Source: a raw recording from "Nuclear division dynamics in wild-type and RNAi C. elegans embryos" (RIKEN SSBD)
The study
A collection of 3D time-lapse DIC recordings of early C. elegans embryos, either wild type or with one gene silenced by RNAi, made to measure nuclear division dynamics.

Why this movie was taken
It is one of the wild-type (N2) recordings in the collection, with no gene silenced and no treatment stated; it was not chosen for any particular event. Imaging is label-free DIC, so there is no fluorescent marker and grey levels reflect optical relief, not the amount of any molecule. The six panels (three across, two down, in reading order) are six focal planes of the same embryo, 3.5 µm apart, not six embryos and not a projection; a nucleus can pass from one panel to the next, or lie between planes. Scale 0.158 µm per pixel as stated; the record does not say whether this is before or after shrinking. 179 frames, 40 s apart, from 0 to 118.7 min; time since fertilisation is not recorded. Anterior is not marked. Each frame was shrunk and divided by its median brightness, so overall brightness changes between frames cannot be interpreted. 26 frames are missing and appear black.

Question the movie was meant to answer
When and where do nuclei divide in a wild-type early embryo, and how do their number, position and timing change over the recording?

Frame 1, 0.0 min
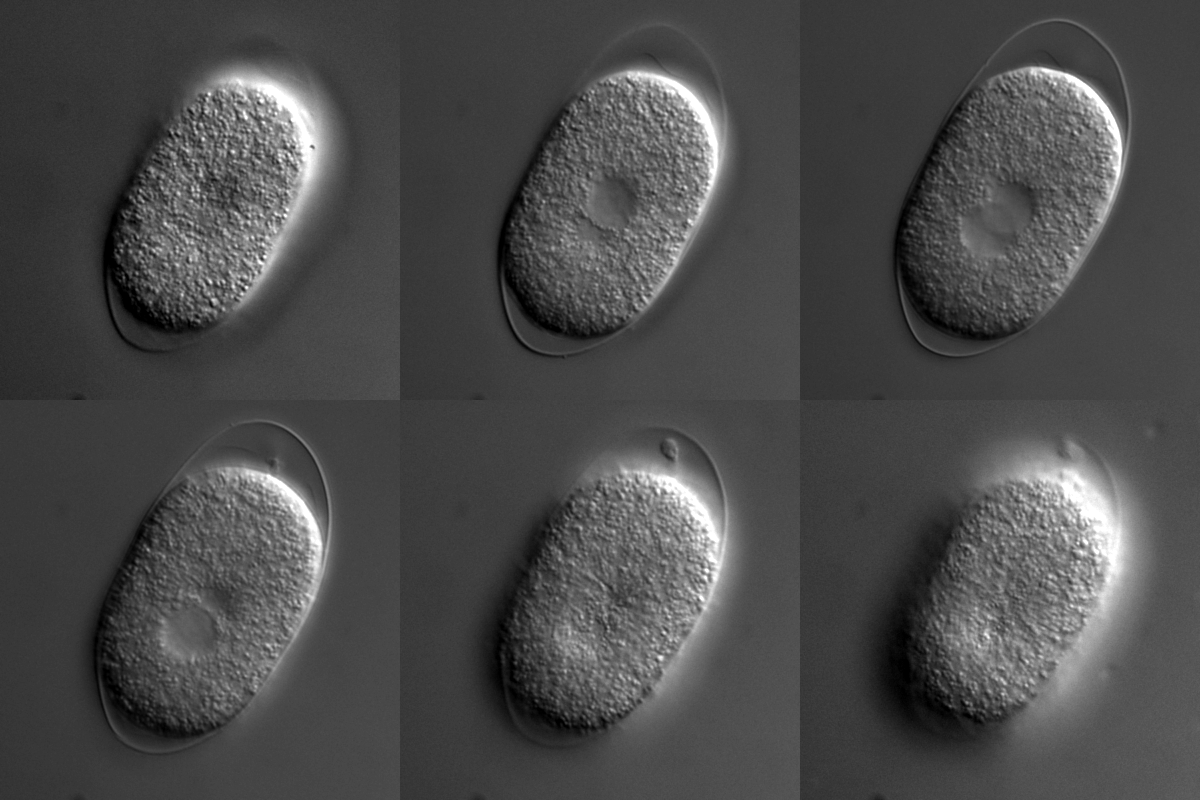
This is a one-cell *C. elegans* zygote that has completed meiosis and is approaching its first mitosis. Its egg and sperm pronuclei have met but not yet mixed their chromosomes: two smooth, round nuclei abut in the third plane, one extending into the plane above and the other into the plane below. Yolk granules and other organelles roughen the cytoplasm, while the pronuclei exclude them. Their clear outlines suggest that the nuclear envelopes are still largely intact, and no furrow divides the cell.

The small body in the space between the zygote and its eggshell is probably a polar body, a product of meiosis. It usually marks the anterior, and the pronuclei lie slightly toward the opposite end, so that end is probably posterior; the first division should test this.

From other work, sperm-derived centrosomes organise the microtubules that bring the pronuclei together, then centre and rotate the pair. PAR proteins polarise the cortex, so stronger pulling at the posterior shifts the spindle and yields a larger anterior AB cell and a smaller posterior P1. None of these molecules is visible here. With no gene silenced, the recording follows the normal order, position and timing of the rapid divisions ahead, giving a reference for the RNAi embryos.

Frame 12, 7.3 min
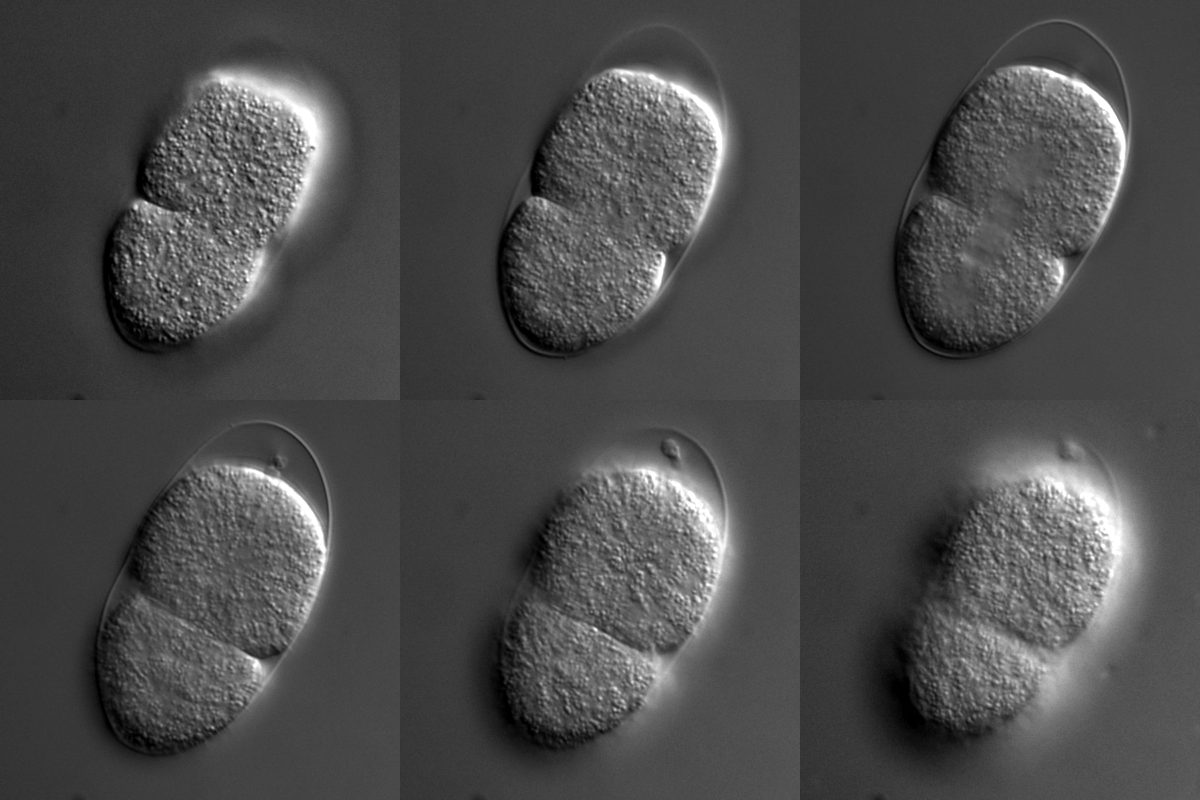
The zygote has gone through its first mitosis and is now well into cytokinesis, splitting unequally. The round pronuclear outlines shrink by 2.7 min and are lost by 4.0 min, as expected when the nuclear envelopes break down and a spindle captures both parental chromosome sets. A faint granule-poor zone along the long axis at 4–5 min is probably the spindle. The cortex indents by 6.0 min, then cuts deeply within 80 s.

The furrow does not close evenly: a membrane already spans the fourth and fifth planes, while cytoplasm still connects the daughters in the second and third. In other work, a RhoA-activated actomyosin ring drives this closure, and anillin and septins make it off-centre.

The larger daughter lies on the polar-body side, supporting that end as anterior: it should be AB, the smaller P1. The size difference fits a posteriorly shifted spindle. No clearly outlined daughter nuclei are visible yet.

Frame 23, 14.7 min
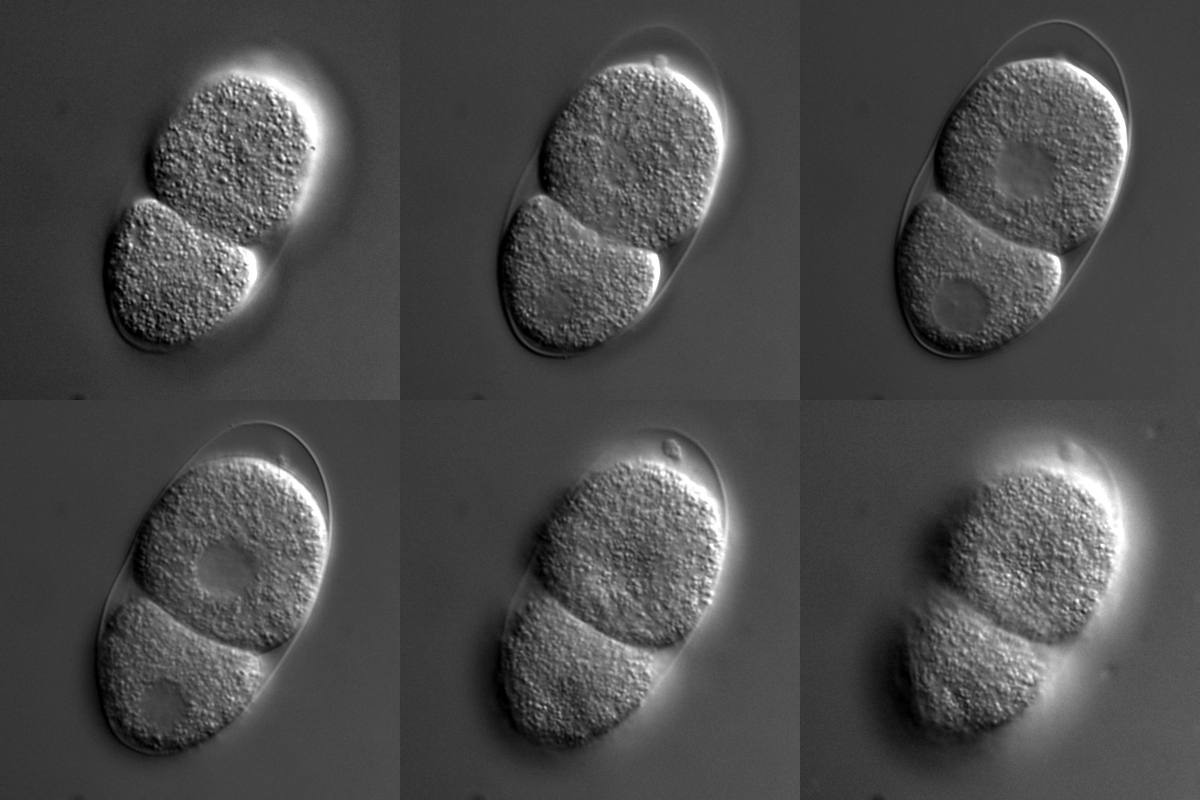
AB and P1 complete their separation, rebuild their nuclei and enter the second cell cycle. The membrane spans the remaining cytoplasmic connection by 8.7 min. P1 then has an irregular granule-poor area, and by 10.0 min both cells have rounded nuclei that subsequently enlarge. This fits envelope reassembly around decondensing chromosomes, followed by import-driven swelling. In other work these early cycles lack gap phases, so DNA replication is probably under way.

The nuclei move apart: AB's travels from beside the new membrane to its cell's centre, while P1's shifts from mid-cell toward the posterior by 13.3 min. Centrosomal microtubules and dynein probably position them, with unequal cortical pulling a possible cause of the P1 displacement. From other work, the P1 nucleus–centrosome complex later moves forward and rotates.

By 14.7 min the previously flat boundary bows into P1, probably because AB is stiffer or more tensed. Both nuclei remain clearly outlined, so neither cell has visibly begun its next division.

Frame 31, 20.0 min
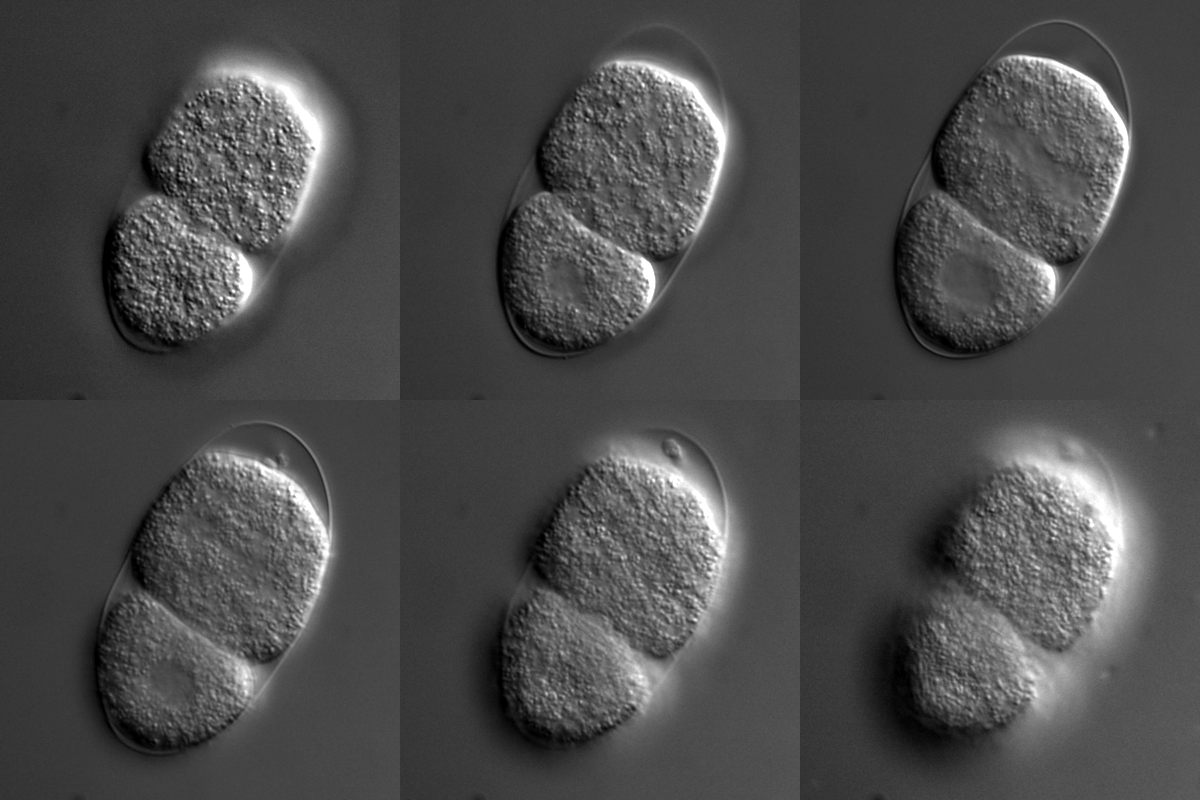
AB enters mitosis before P1, so the two daughters are now out of step. AB's nucleus stays outlined to 17.3 min, looks smaller at 18.0 min and is gone by 19.3 min, as expected when its envelope breaks down. By 20.0 min a granule-poor band crosses AB obliquely, largely transverse to the embryo's long axis. This is probably the spindle, perhaps already in anaphase: AB's sides have flattened and one end pushes alongside P1, tilting their boundary. The skew starts as the cell lengthens in a confining eggshell, but confinement need not be its cause; turning of AB's cortex could also swing the cell. No furrow is visible yet.

P1's nucleus moves from the posterior to mid-cell by 17.3 min, then largely stays there, still recognisable at 20.0 min. This supports the expected forward migration, probably by dynein pulling on microtubules; the centrosome rotation itself cannot be resolved.

In other work, AB's lead comes from its greater PLK-1 and nuclear CDC-25 activity, plus stronger checkpoint delay in P1 (PMC7859328).

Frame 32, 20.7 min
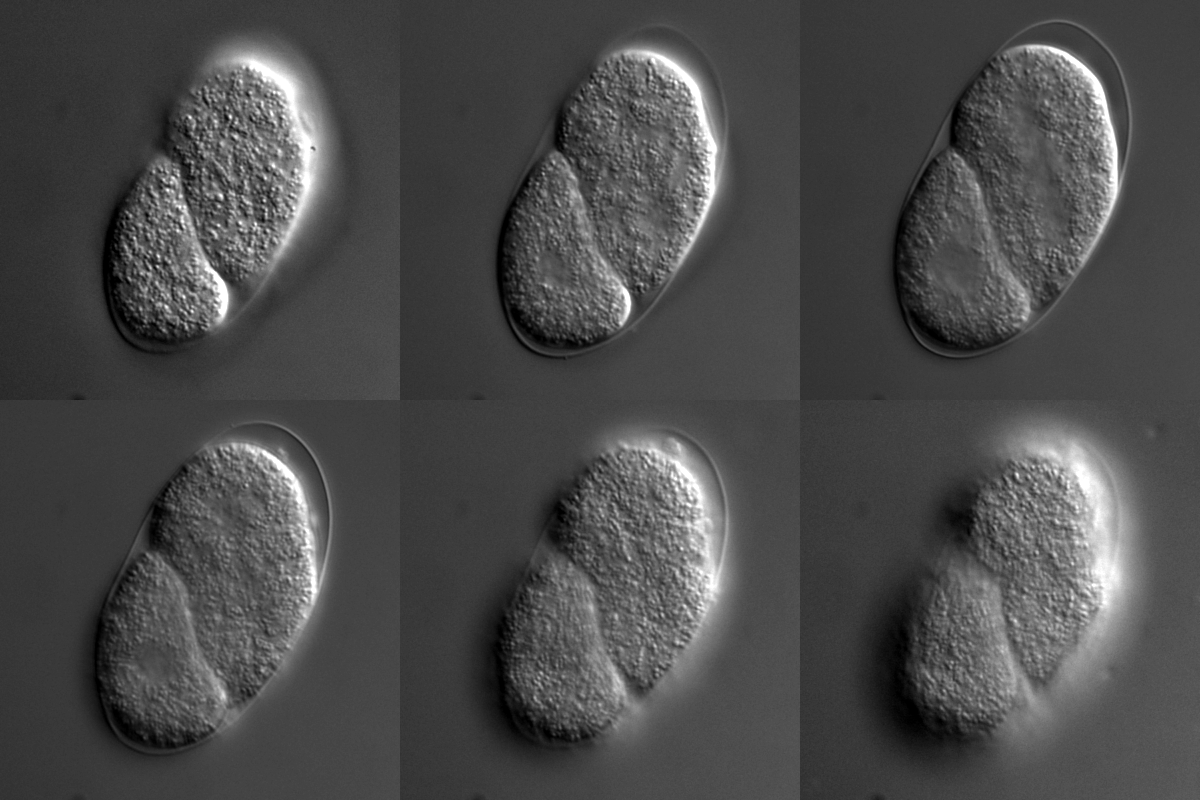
AB elongates abruptly and swings towards the embryo's long axis, turning its oblique, mainly transverse division into a roughly anterior–posterior one. Within 40 s one end slides well down along P1 while the other moves forward, and the granule-poor band in AB now runs along the cell's new length. This supports anaphase, with astral pulling and midzone sliding probably driving the poles apart inside a confining eggshell. The swing itself probably owes more to the cortex: in other work, raising or lowering AB's counter-rotating actomyosin flow changes how fast the spindle skews without changing how fast it elongates (PMC7394549). Neither flow nor force can be seen here. No clear furrow cuts AB yet.

P1 yields to this push, becoming a wedge against the opposite side of the shell as their boundary tilts steeply. In other work, this skew makes the dorsal–ventral axis visible: AB's rear daughter, ABp, becomes dorsal and P1's daughter EMS ventral. If so, the side AB is sliding along is probably future dorsal.

P1's nucleus has lost its crisp round outline and become an irregular granule-poor area, so its envelope is probably starting to break down, though squeezing by AB could also distort it.

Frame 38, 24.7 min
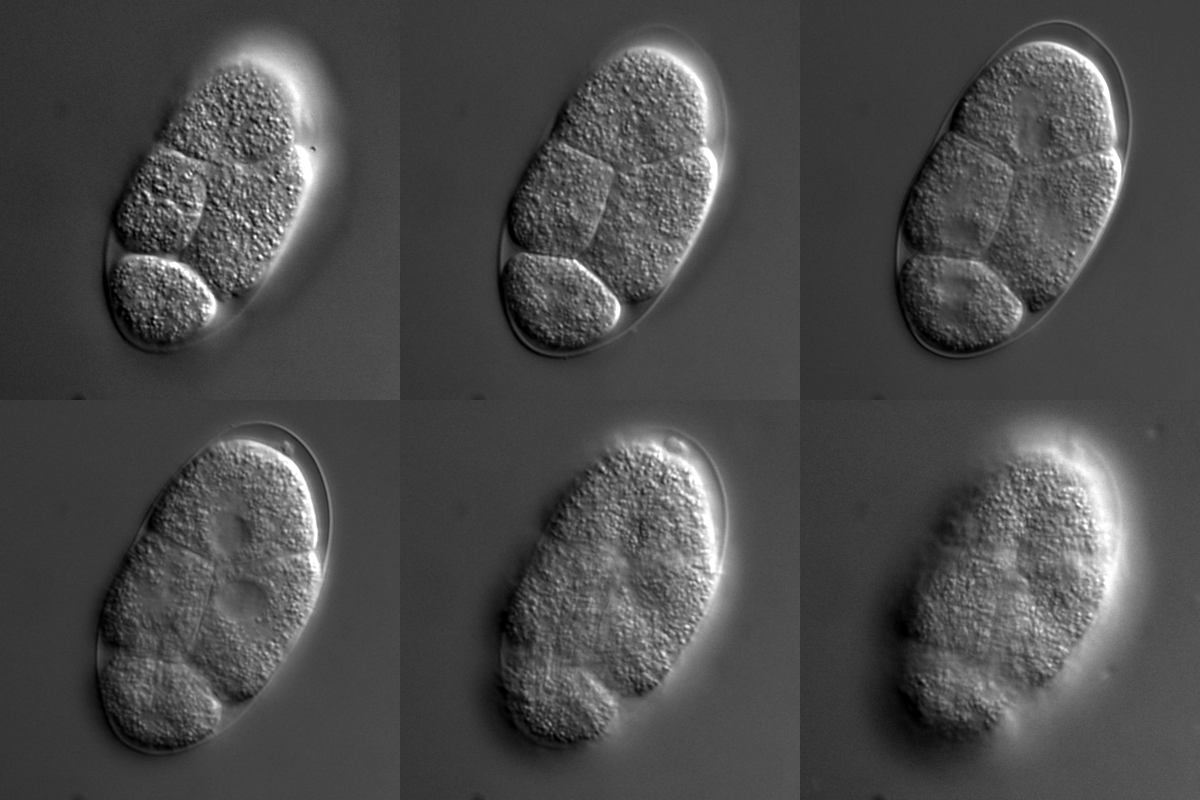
AB and P1 finish their second-round divisions in sequence, making a four-cell embryo. AB's furrow is already deep in the upper planes at 22.0 min, while cytoplasm still links its daughters in the middle planes. P1 then stretches along the embryo's length around a granule-poor, probable spindle band. Its furrow is clear by 23.3 min, deeper in the lower planes, and separates most of the daughters by 24.0 min. This trails AB's by roughly 1–3 min and supports P1's suspected envelope breakdown.

AB's similarly sized daughters become ABa and ABp; P1 yields a larger EMS and smaller posterior P2. The AB nuclei are clearly rounded by 24.7 min, while smaller clear areas in EMS and P2 suggest nuclei still reforming.

The skewed AB division leaves a diamond in which ABp, but not ABa, touches P2. In other work, P2's APX-1 activates GLP-1/Notch in ABp, while its MOM-2/Wnt helps polarise EMS, so this packing determines who receives which signal.

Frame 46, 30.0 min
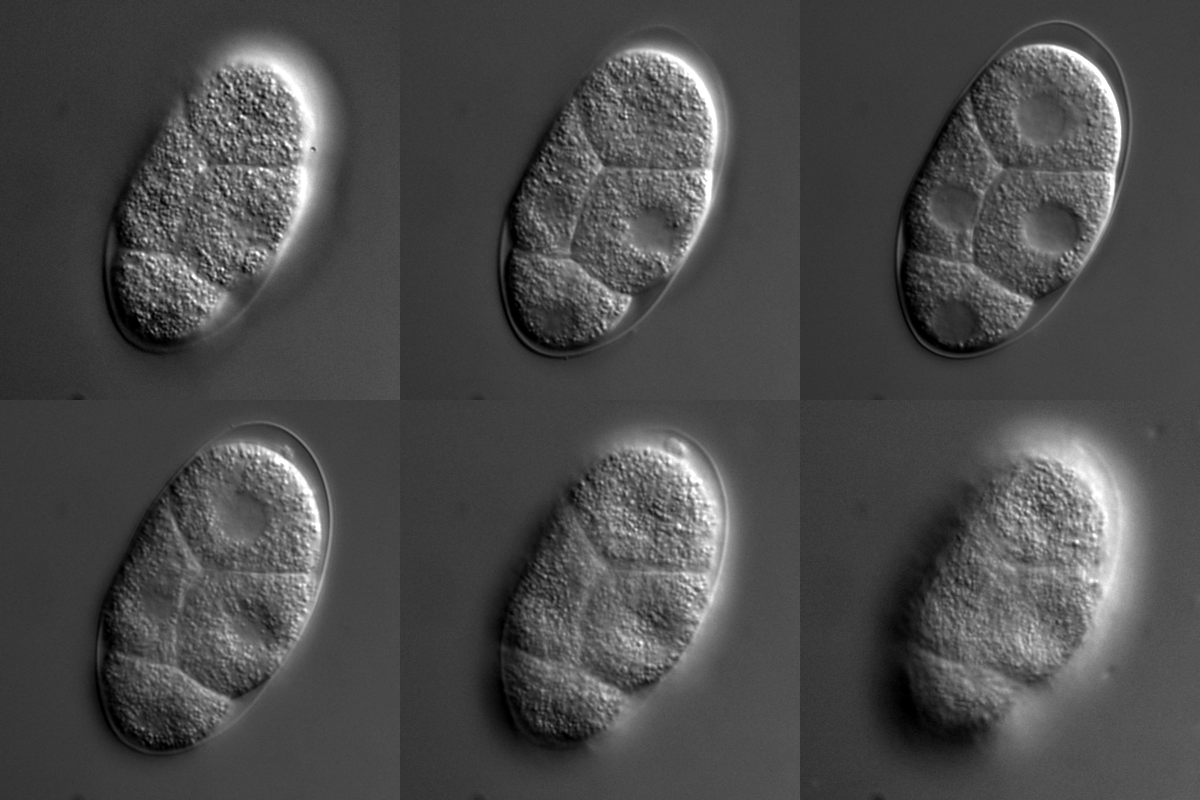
All four cells are in interphase, rebuilding and swelling their nuclei while they settle against one another. By 27.3 min each has a rounded, granule-free nucleus. Those in ABa and ABp grow most and are clearly larger than those in EMS and P2 by 30.0 min, consistent with their earlier mitotic exit and larger cells. Nuclear import and DNA replication probably drive the growth. All four nuclei stay outlined, so no third-round division has visibly begun.

P2's nucleus moves from mid-cell towards its posterior end, echoing P1's earlier shift; microtubule-based pulling is a likely cause.

P2 loses its rounded shape, mostly after 28 min, and flattens against ABp and EMS, while EMS extends forward alongside ABa. Cortical relaxation after mitosis and cadherin-based adhesion probably contribute. P2's broad contacts with ABp and EMS now provide the surfaces for the expected Notch and Wnt signals, although signalling itself is invisible here.

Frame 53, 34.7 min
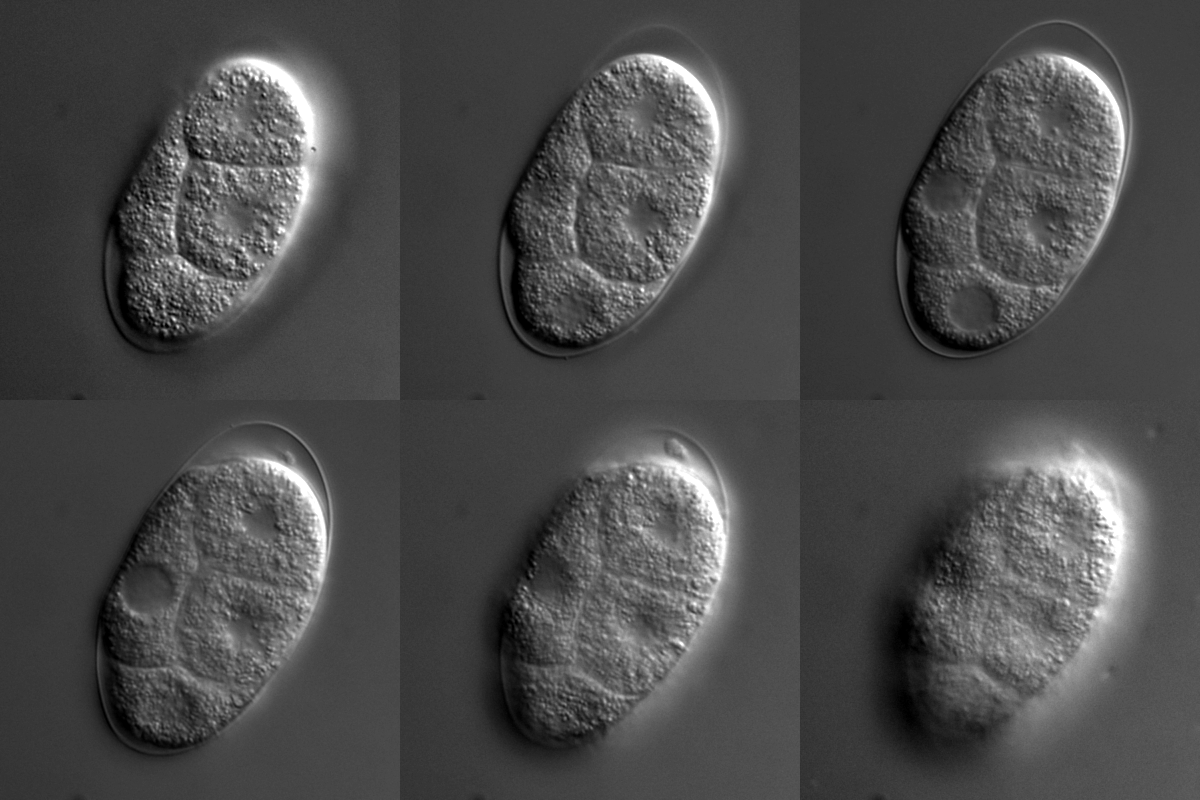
ABa and ABp enter mitosis almost together, while EMS and P2 remain in interphase. At 33.3 min the AB nuclei are smaller and less round than at 30.7 min; by 34.7 min only small, irregular granule-poor areas remain, as expected once the envelopes break down. The frames between are missing, so exact onset is uncertain, but the AB cycle lasts roughly 14–15 min.

Each AB clearing now recurs through several planes at nearly the same place, so both spindles probably lie close to the optical axis. Because the anterior–posterior and dorsal–ventral axes lie within the image plane, this means a mainly left–right division, the orientation known from other work. Both cells also become better outlined in the top plane, consistent with mitotic rounding or early elongation. Neither shows a furrow.

EMS and P2 keep round, sharply outlined nuclei. P2's moves back toward mid-cell, as P1's did, and EMS's shifts slightly forward and deeper, probably through microtubule pulling. Their delay extends the AB-first order.

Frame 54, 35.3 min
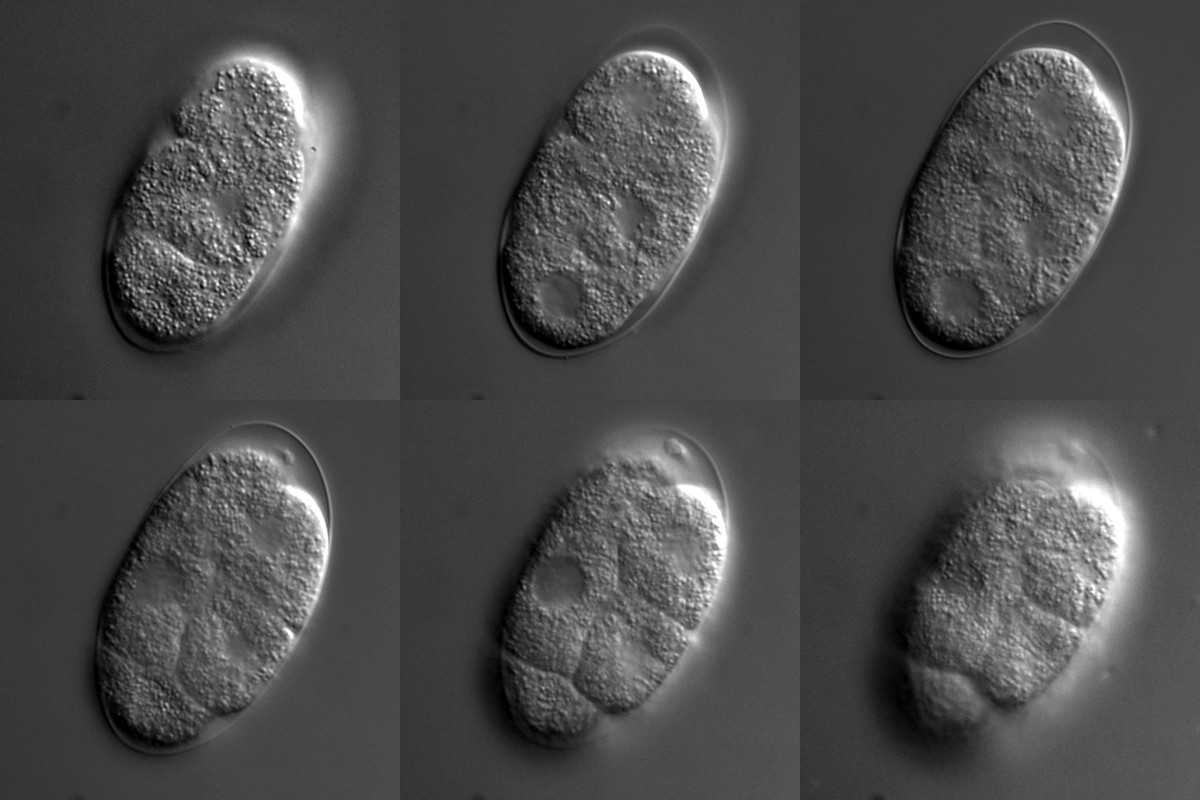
ABa and ABp probably enter anaphase together, and their lengthening abruptly rearranges the embryo within 40 s. The previously nearly vertical line of granule-poor areas in each cell now slants through depth: its upper end lies more anterior and ventral, its lower end more posterior or dorsal. This supports left–right spindles skewing as they elongate. If the first panel is nearest the viewer, the upper side is embryonic left, so the tilt matches the known anterior shift of left AB daughters. In other work, chiral actomyosin flow drives this skew.

In the upper planes the AB cells now spread over the ventral side, displacing EMS. EMS's nucleus sinks about one plane while P2's rises slightly, suggesting that the shell-confined embryo also partly rolls about its long axis. Both nuclei remain round, so their shifts are probably passive and neither cell has entered mitosis.

A new step in the deep anterior outline could be an early ABa furrow or merely a cell border; no completed division is visible.

